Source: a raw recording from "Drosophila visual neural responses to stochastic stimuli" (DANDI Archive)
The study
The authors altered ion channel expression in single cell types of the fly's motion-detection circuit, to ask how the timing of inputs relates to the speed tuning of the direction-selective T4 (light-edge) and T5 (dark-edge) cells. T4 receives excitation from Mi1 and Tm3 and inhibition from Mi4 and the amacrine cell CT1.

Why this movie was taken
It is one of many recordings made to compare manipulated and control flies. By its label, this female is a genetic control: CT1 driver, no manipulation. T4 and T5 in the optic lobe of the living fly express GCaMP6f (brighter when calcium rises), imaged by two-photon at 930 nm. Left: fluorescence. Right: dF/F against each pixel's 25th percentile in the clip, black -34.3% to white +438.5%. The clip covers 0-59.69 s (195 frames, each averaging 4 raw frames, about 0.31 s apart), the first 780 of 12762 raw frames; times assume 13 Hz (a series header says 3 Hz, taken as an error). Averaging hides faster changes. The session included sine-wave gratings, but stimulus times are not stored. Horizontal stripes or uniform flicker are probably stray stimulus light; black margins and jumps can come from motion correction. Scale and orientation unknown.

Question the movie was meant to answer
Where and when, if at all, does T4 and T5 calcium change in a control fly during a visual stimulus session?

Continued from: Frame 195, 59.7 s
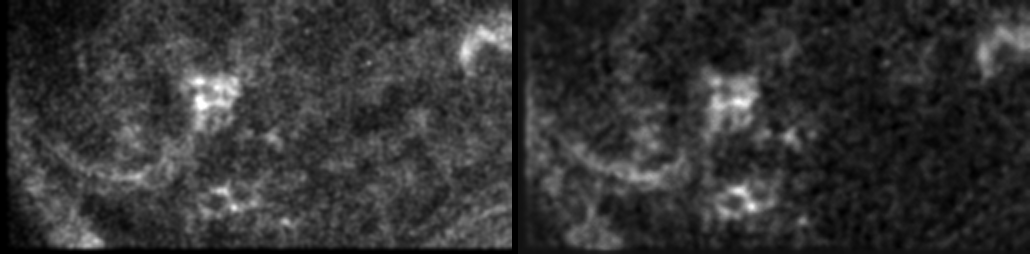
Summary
T4 and T5 compare light signals from neighbouring points in visual space. Differently timed excitation and inhibition favour one direction of motion; the resulting depolarization admits calcium and brightens GCaMP6f. In this control, a widespread rise at 0.3 s faded by 2.5 s. Calcium then rose in episodes separated by quiet: about 8.6–13.8, 23.4–25.8, 28.9–36, 45.8–48.6 s, and from about 57 s to the end. Four travelling waves stand out, each crossing more than half the field in about 2–2.5 s. Those at 11.4–13.5 and 23.4–25.5 s ran one way; those at 33.5–35.7 and 45.8–48.6 s ran back along an offset path. Stray background light was higher after the first and third waves and fell around the second and fourth. The likely stimulus is a light edge, then a dark edge, in one direction, then both in the other, driving T4 and T5 alternately. A second pattern, a curved band, forked cluster and far-edge cluster, rose mostly in place at 8.9–11, briefly at 33 and at 57.5–59.7 s. Signals halved in 0.3–0.4 s, as expected of GCaMP6f in fly neurons (0.43 s in larval boutons, PMC4846379).

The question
Answered for where and when; partly for why. T4/T5 calcium changes in narrow strips of swellings, one group after another, in thin processes near the margins, and in a few fixed clusters; much of the neuropil stays near baseline. Inactive tissue stayed within about three pixels throughout, including the visible part at 12.0–12.3 s, so movement explains little of this; a slight focus change cannot be excluded. Waves with the same order and similar times appear in several other flies of the dataset (clearly in three for the second wave, two for the fourth), so they are almost certainly visual responses. The 28.9–32.6 s response has no such support. During 14–21 and 36.5–45 s the field is evenly brighter by about 13–16% dF/F, which is stray light, not calcium. Edge polarity and direction are inferred, since stimulus records are missing; speed tuning cannot be read, and this clip says nothing about CT1 manipulation.

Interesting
1. Opposite waves use parallel, offset paths. They could be adjacent lobula plate layers with opposite preferred directions, as known for layers 1 and 2 (PMC5582866). Fairly confident of the offset, which another control also shows; moderately confident of the layers. Registering the plane to layer markers while moving edges both ways would test it.

2. A margin patch responds in the two brightening waves (about 200% and 150%) but not in the two darkening ones (12–15%), whereas a thin segment and arc on that side respond best to darkening, in both directions. They could be T4 dendrites in the medulla and T5 dendrites in the lobula. Moderate to low confidence; separate T4 and T5 drivers would decide.

3. The fixed pattern returns as the screen brightens, before or beside the waves. It could be T4 cells tuned to another direction, or a response to the brightness step itself. Low confidence. Edges in four directions and full-field flashes, with logged times, would separate these.

